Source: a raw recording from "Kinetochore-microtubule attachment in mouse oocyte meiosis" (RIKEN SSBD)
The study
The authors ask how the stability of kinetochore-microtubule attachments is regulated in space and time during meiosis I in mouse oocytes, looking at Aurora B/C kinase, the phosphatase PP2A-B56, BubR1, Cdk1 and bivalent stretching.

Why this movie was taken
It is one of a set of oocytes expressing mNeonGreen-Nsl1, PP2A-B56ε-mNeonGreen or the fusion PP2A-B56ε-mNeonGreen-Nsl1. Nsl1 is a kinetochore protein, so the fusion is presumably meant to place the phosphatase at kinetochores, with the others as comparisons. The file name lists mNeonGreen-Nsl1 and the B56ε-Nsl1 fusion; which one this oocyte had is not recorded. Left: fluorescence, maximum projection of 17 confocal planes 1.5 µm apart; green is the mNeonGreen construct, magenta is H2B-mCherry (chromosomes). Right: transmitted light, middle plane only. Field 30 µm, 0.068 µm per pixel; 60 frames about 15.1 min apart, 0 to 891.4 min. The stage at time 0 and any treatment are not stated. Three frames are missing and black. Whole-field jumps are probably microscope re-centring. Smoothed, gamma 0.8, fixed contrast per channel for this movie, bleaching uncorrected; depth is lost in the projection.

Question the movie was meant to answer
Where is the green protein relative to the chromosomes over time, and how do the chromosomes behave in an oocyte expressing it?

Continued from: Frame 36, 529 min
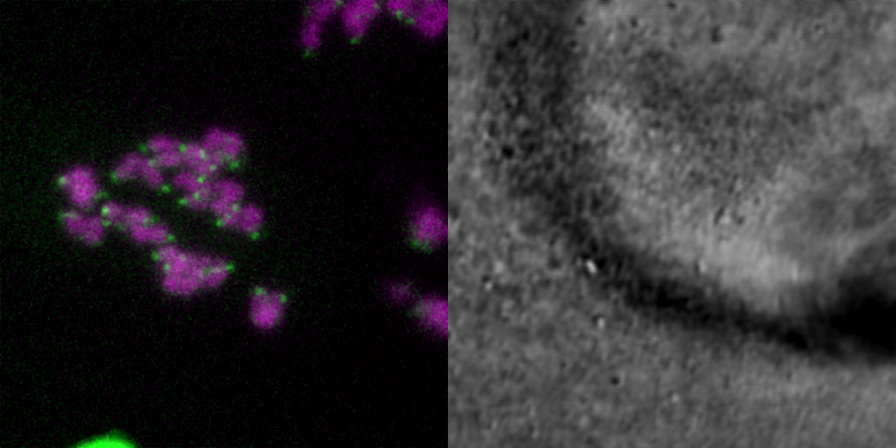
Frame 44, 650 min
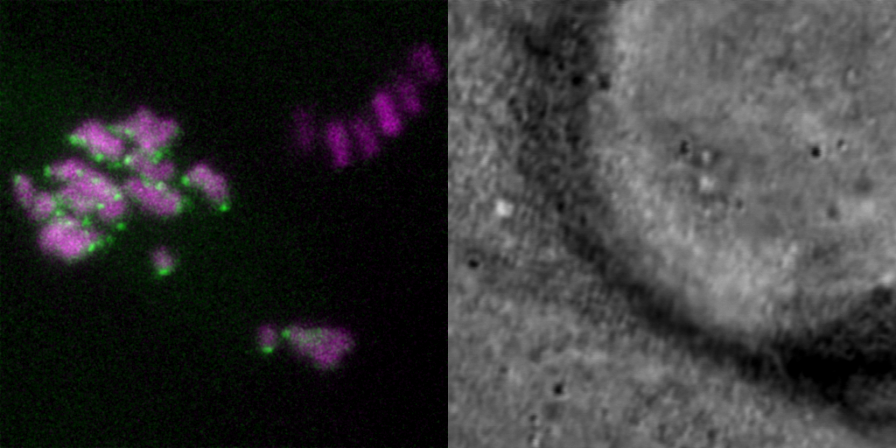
Two chromosome sets are now organising separately in what is probably meiosis II, about 10.3-10.7 h after envelope breakdown. The retained set briefly tightened into a band by 589 min, taking in the chromosome that had lain about 5 µm away, but is still ragged at 650 min. Many mNeonGreen foci face across its chromosomes, so pulling probably continues without a settled plate.

Several chromosomes remain outside. One with two foci reached the group's edge late; a small body with a single focus could be a lone chromatid or a chromosome seen end-on, and another cluster lies farther off.

The other set went from scattered chromosomes at 574 min to a ring at 635 min, then a row of parallel rods at 650 min. A belt or plate turning from face-on to edge-on would explain this. Its foci vanished as H2B dimmed, so depth may be responsible. The diffuse mNeonGreen haze supports two spindles: a long band runs through the retained set toward the distant cluster, as a similar band did along the meiosis I spindle, and a fainter patch accompanies the other set, with darker cytoplasm between at 589 min. The haze probably marks organelle-poor spindle regions rather than one whole cell. The other set overlies the large rounded region, so it probably lies in a polar body, which would be large, but no membrane between the sets is resolved.

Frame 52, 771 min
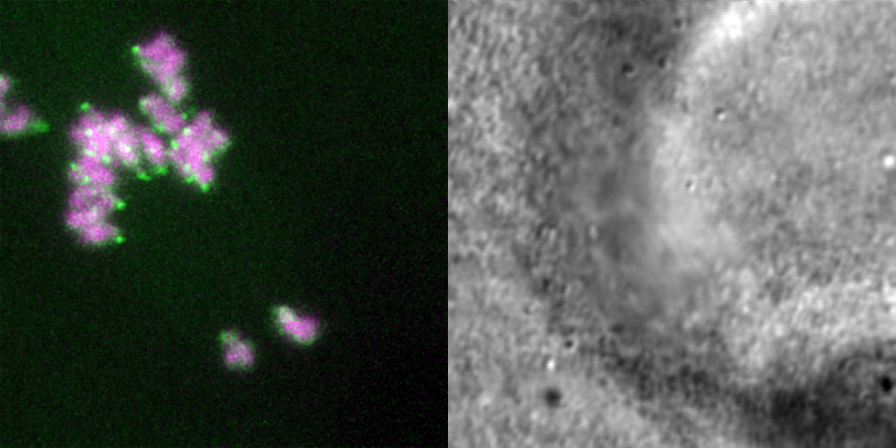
The retained chromosomes gained order and then lost it, about 10.6-12.7 h after envelope breakdown. By 710-725 min they lay as parallel, staggered rods with many mNeonGreen foci at the tips, as expected if unlabelled microtubules pull along a shared axis. By 740-755 min this order had broken into two clusters with a trailing chain, and at 771 min these form a bent, partly rejoined mass. Spindle rotation or distortion, or unstable attachments, could cause this. It does not look like anaphase: no two sets part poleward, and the foci stay bright.

The small single-focus body apparently joined the group by 665 min. The farther cluster resolved into two bodies still about 12 µm away, with foci mostly toward the group, so they are probably not bioriented. Other chromosomes appear from 695-725 min on the opposite side of the group, so stragglers may lie toward both spindle ends.

The other set's foci reappeared at 695 min, supporting depth as the reason for their loss.

Rods about 5-6 µm long with tip foci are long for sister pairs, which carry adjacent kinetochores. Many also hold foci along their length, so chromosomes overlapping end to end are likelier than bivalents that never separated, but neither can be excluded.

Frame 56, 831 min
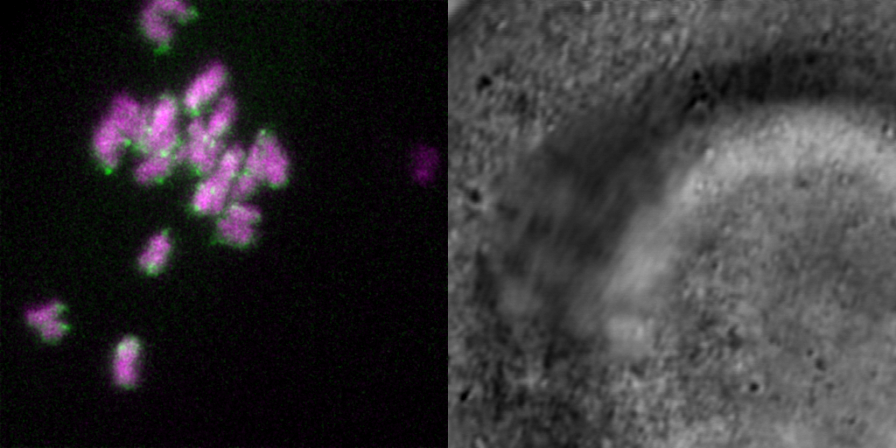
The chromosomes are realigning along a shared axis but still form no plate, about 13.4-13.7 h after envelope breakdown. By 831 min the bent mass had become mostly parallel rods, many with mNeonGreen foci at or near their tips. The streaks in the smooth zone, probably spindle fibres, follow the same direction. Rods, streaks, outliers and the neighbouring rounded region turned together by about 60°, so the oocyte probably rotated as a whole. The lost order I stressed at 771 min was therefore temporary, and may partly have been a changed viewing angle.

One chromosome has left the group: it projected at 801 min and stood about 2-3 µm clear by 831 min, moving toward the two outliers. Its foci lie at opposite ends, so uneven pulling on unsettled attachments is likely. The outliers remain roughly 10-11 µm out, one now splayed with foci on one side, so probably not bioriented.

The kinetochores keep their construct: against their surroundings the foci stand out about as much as before. Only the diffuse mNeonGreen background dims, and it falls together with the transmitted-light brightness, so this is an imaging change rather than loss of protein. No sets separate, so there is no second anaphase.

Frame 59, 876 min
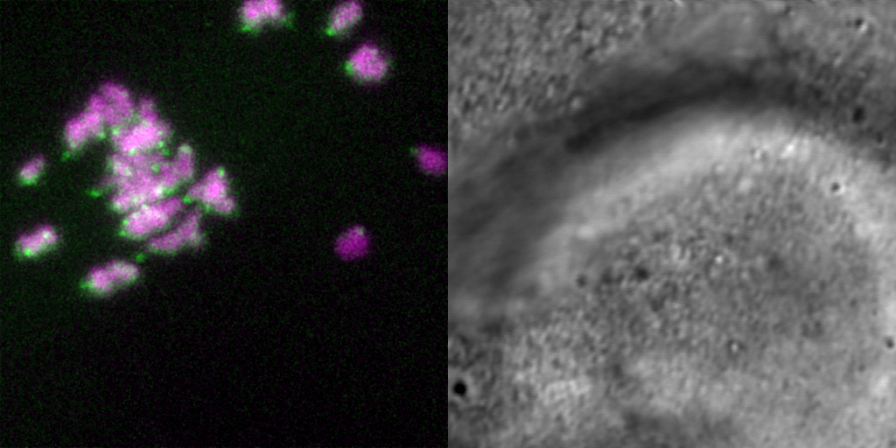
The chromosomes are drawing together into a loose, plate-like band, about 14.1-14.4 h after envelope breakdown, but congression is incomplete. At 846 min they were still parallel rods spread across a ragged row; by 876 min most lie packed side by side in a band about 11-12 µm long. Rods and transmitted-light streaks turned together by roughly 30°, so the spindle, or the oocyte around it, probably rotated, and a changed view may explain some of the compaction.

Many mNeonGreen foci sit at rod tips facing either side, fitting opposed pulling, but others lie within the band, so centring is unsettled. Condensed chromosomes remain stranded on both sides of the band along the rod axis. Three lie on one side, the nearest about 2 µm away; others with foci lie over 10 µm off on the opposite side, and at least one of them was probably already at the field edge at 831-846 min. The diffuse mNeonGreen band, probably the spindle region, runs through the core toward both groups, so the stragglers probably lie nearer its two poles. The missing time point and rotation prevent matching them securely to earlier outliers.

The foci persist, and no sets part, so there is still no second anaphase. Arrest at metaphase II would be normal, but these stragglers would not.

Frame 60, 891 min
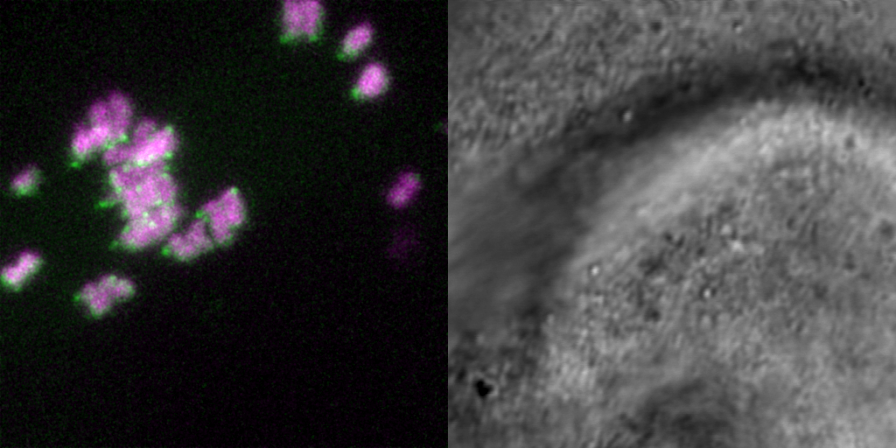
The central chromosomes are packing into a tighter plate-like core, but others are leaving it, so congression is still incomplete about 14.4-14.6 h after envelope breakdown. Rods that were distinguishable at 876 min now nearly merge, with many mNeonGreen foci along the core's two opposite rims, as expected if kinetochores are pulled toward opposing poles. One focus still projects about 1-1.5 µm ahead of the chromatin, probably a kinetochore stretching its centromere under tension.

Two chromosomes at one end of the band have moved slightly clear of it as neighbours, and another clump remains offset. The three nearby stragglers have not rejoined; the middle one moved about 2 µm, mostly away, and the nearest looks more splayed. Unsettled attachments probably cause this, although rotation may contribute.

No sets part, so the movie ends without a second anaphase. The construct stays mainly at kinetochores, but its identity and any causal role in the misalignment remain unresolved.

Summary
Meiosis I must attach homologous kinetochores to opposite poles, align the bivalents and then separate homologues. This oocyte began in prophase arrest, with kinetochore signal in a few patches. Its envelope broke down between 15 and 30 min. Bivalents individualised and formed a prometaphase belt by 106-151 min, with most kinetochores facing inward, as if unlabelled microtubules pushed the arms outward. From 196 to 227 min they turned onto a shared axis and stretched, with kinetochores at opposite tips. Congression followed, giving a loose plate by 287 min with two bivalents outside. Anaphase I began between 332 and 347 min, and the laggard had apparently rejoined its set by 363 min. The construct then appeared between the separating sets, in a wide array at 363 min and a compact hollow body by 393 min, probably midzone and then midbody. The set I followed stayed condensed and entered what was probably meiosis II by 453 min. It repeatedly gained and lost order, from 529 min to a plate-like core with stragglers at 891 min. I saw no second anaphase. Polar body extrusion is likely, but the new cell boundary was never resolved.

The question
The movie answers this partly. The location is clear: mNeonGreen marks discrete foci on chromosomes, facing inward in the belt (151 min), at the tips of stretched bivalents (287 min), and on poleward-leading edges at anaphase (347 min). Foci weakened by 363 min, returned by 423-453 min and persisted without clear loss to 891 min. A second, H2B-free signal probably marked the central spindle and midbody (363-499 min), and faint haze followed the spindle regions. Bivalents oriented before aligning, and anaphase began with imperfect alignment; later chromosomes failed to form a complete plate (529, 891 min). The movie cannot say whether phosphatase targeting caused this: the construct is unrecorded, microtubules are unlabelled, and three sibling oocytes shown for comparison also have unrecorded constructs.

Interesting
1. Kinetochore signal fell at anaphase I and recovered within about 60-90 min, while H2B stayed bright. Three sibling oocytes show a similar fall and recovery, so it is probably a general feature of meiotic exit and re-entry. Falling and rising Cdk1 activity may control construct binding; a sensor shows that pattern in mouse oocytes (PMC12214816), but the link is untested. Test: measure foci against a stable centromere marker in full-depth stacks, with Cdk1 inhibition.

2. Anaphase I began about 5-5.5 h after envelope breakdown, despite imperfect alignment; the three siblings took about 6-7.6 h. Mouse oocytes are known to divide despite a few misaligned bivalents (PMC3898714), or the checkpoint was silenced early. The timing is fairly secure; the explanation is not. Test: image Mad2 and securin, comparing Nsl1, fusion and phosphatase-dead fusion oocytes.

3. The H2B-free signal compacted from at least 14 µm to about 5 µm between 363 and 393 min, as a midzone narrowing into a midbody would. One sibling showed only a small compact spot. PP2A-B56 acts with KIF4A at the central spindle in other cells (PMC7108865), so the fusion may be present here. Confidence in the midbody is moderate, in the construct low. Test: co-image PRC1 or MKLP1 in oocytes of known construct.

4. A second chromosome set apparently formed a ring and then parallel rods (635-650 min) near a large rounded region, with its own faint haze. It may have built its own spindle, perhaps in a large polar body. Confidence is low to moderate, since rotation and overlap could mimic this. Test: whole-oocyte imaging with membrane and tubulin markers, plus chromosome counts.

